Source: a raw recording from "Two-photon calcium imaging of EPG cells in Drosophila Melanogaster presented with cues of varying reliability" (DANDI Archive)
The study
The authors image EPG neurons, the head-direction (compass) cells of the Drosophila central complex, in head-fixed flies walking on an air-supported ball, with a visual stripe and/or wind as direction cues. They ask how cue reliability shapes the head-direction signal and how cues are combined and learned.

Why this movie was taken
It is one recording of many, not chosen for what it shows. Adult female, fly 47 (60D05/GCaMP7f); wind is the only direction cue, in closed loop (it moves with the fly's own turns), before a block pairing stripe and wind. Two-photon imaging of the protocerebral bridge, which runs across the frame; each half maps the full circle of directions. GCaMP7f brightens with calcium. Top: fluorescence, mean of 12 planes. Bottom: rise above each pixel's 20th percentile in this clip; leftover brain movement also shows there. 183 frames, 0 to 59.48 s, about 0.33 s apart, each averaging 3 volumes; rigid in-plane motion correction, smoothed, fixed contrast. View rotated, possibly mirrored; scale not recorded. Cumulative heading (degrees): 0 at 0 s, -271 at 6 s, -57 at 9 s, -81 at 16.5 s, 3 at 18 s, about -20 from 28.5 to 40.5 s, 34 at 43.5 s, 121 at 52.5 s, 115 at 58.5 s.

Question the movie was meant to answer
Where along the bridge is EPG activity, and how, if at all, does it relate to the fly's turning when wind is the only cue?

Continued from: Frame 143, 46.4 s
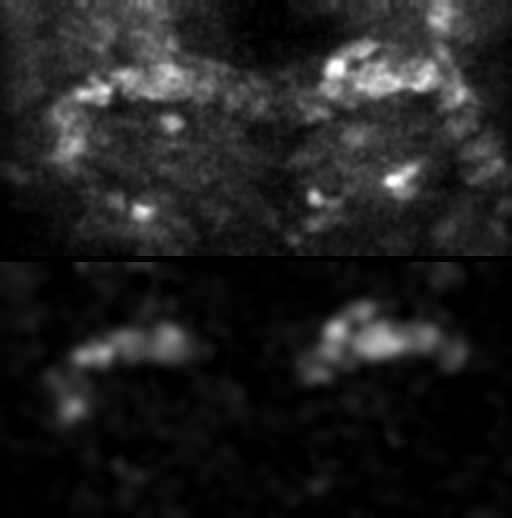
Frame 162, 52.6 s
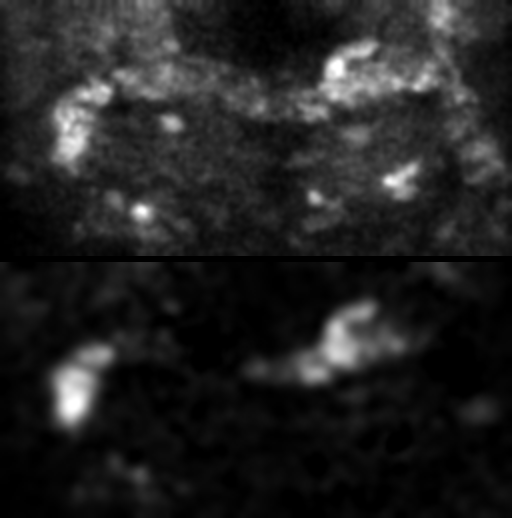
The compass bump steps forward in two bursts, the second a swing to the seam that coincides with the fly's main turn. At about 48 s both peaks brighten and move about half a glomerulus: the first half's lateral arm and bend strengthen, the second half's medial arch leads, and heading is up to 68°. Through 51.6 s EPG activity then stays broad and moderate with little net movement, while heading wavers between 47° and 63°. By 52.6 s the first half's lateral arm is the strongest site and its medial band nearly silent, while the second half's peak has moved to its medial end. Both peaks have shifted by one and a half to two glomeruli and sharpened.

Heading rises 58°, from 63° at 51 s to 121° at 52.5 s, so PEN drive in this turn probably moves the bump, with inhibition and GCaMP decay clearing the trailing side. The bump does not lag the turn within the resolution of the heading record; a wind contribution is possible. Faint signal near the midline and in the second half's lateral arm suggests the predicted crossing has begun.

Heading is now 121°, and -271° at 6 s equals 89° on the circle, when the bump reached a similar region from the opposite direction. The return supports a largely preserved circular map, though individual turns were not tracked exactly.

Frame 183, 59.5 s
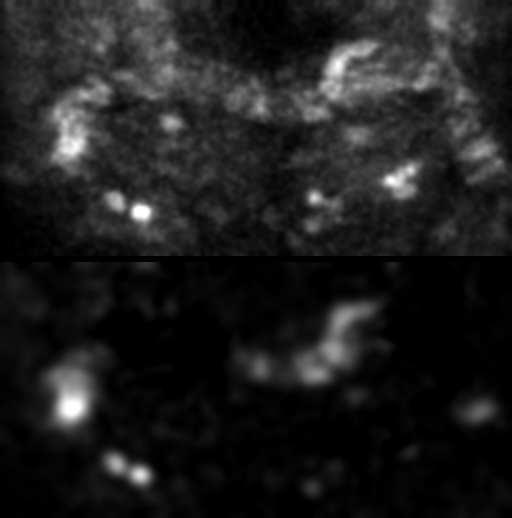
The compass bump mostly holds its place across the seam, as expected now that heading has settled (121° at 52.5 s, 115° at 58.5 s). EPG activity stays in the first half's lateral arm and the second half's medial end through about 57 s, then dims and narrows. By 59.5 s the first half's bend and the second half's lateral flank have faded most. Weak signals at the first half's medial end and in the second half's outer arm are clearer, so the bump has probably crept on by less than one glomerulus. These flanks flicker in rough opposition to the first half's bend, which may reflect small turns rocking the bump.

Activity lasts several seconds without much net turning, so my claim that wind cannot keep the bump strong was too general; walking or arousal may set its gain. Off-bridge spots brighten, so some focal change is possible.

Overall, one bump follows turn direction, approximately rather than exactly; whether wind or self-motion guides it remains unresolved.

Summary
EPG neurons form a ring-like heading map that is laid out once in each half of the bridge. Other work shows that recurrent excitation and broad inhibition sustain one bump, which PEN neurons shift during turns (PMC5440168). Here the bump appears as matched peaks. After a diffuse start, it crossed the seam of the map by 2.3 s, slipped back although the fly kept turning, and re-advanced until about 5.9 s. It then swept back at 7.8-8.2 s, during a 214° positive turn. It dimmed near 11 s, stepped one way and back with a small turn and counter-turn (14.4-16.0 s), and moved about 100° with an 84° positive turn by 18.3 s. It then moved on by about another glomerulus without a net turn, stayed there from 20.6 to 25.5 s, and returned by 27.1 s. While heading stayed near -20°, activity sank almost to baseline (30-40 s). It reawakened from 40.5 s about one glomerulus from its last readable position, advanced with the final positive turn, and reached the seam from the other side by 52.6 s. It stayed there, with slight creep, to 59.5 s. PEN drive is inferred throughout, not seen.

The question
The movie answers this partly. EPG activity is one bump occupying corresponding sites in both halves, and it looks like four patches when it straddles the seam. Its movement follows the fly's turning: over 1.5 s steps, bump shift and heading change correlate at about 0.84, with about 0.6° of bump movement per degree turned. Small and medium turns at 15-18 and 51-52.5 s are tracked nearly one to one; the large turns before 9 s are under-tracked, by about half on the way out. The bump's offset from heading stays within a broad band, with a spread of about 26° where the bump is readable, and shows no lasting slip, but it wanders. From 20.6 to 25.5 s the bump sat about one glomerulus off while heading hardly changed, and then came back. The quiet period is unreadable. Heading is sampled every 1.5 s, and closed-loop wind turns with the fly, so wind and self-motion guidance cannot be separated.

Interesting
1. The bump moved without the fly turning. Between 18.3 and 20.6 s it advanced about 50° in both halves with heading within a few degrees, stayed displaced for five seconds, then returned about 65° with an 11° turn. Drift followed by a wind correction would fit. Confidence is high for the mismatch and low for the cause. Repeating this with the wind off, or with its source rotated, would show whether the return needs wind.

2. The bump nearly vanished at about 37 s, then returned about one glomerulus from its last position, before any recorded turn. In another fly recorded with wind only, which held its heading within about 5° for most of a minute, the bump also disappeared and came back in much the same glomeruli; in a later recording of this fly it stayed visible, though dimmer, through more than 20 s of steady heading. So a heading memory probably survives stillness but can drift, and collapse to baseline is not inevitable. Reappearance is clear; the cause is uncertain.

3. Some off-bridge processes may be heading-tuned. The paired spots near the first half's lateral tip are bright when that tip is active, at about 4-9 s and after 53 s, and lag it by about a second. The forked process is bright from about 9 to 19 s, while the second half's lateral arm is active, and follows that arm closely. I dismissed parts of this signal too readily at first; they could be EPG neurites with slow calcium. Only a few visits support this, and focal change remains possible, so confidence is moderate to low. Tracing single labelled EPG neurons, with a calcium-insensitive reference dye, would test it.

4. Bump amplitude rises with the amount of turning, as in other work (PMC5440168), yet stays substantial from 21 to 25 s and 53 to 57 s without much net turning. Gain may follow walking or arousal as well. Confidence is moderate for the pattern, low for the cause. Full-rate ball velocities could be regressed against amplitude, then PEN neurons silenced.

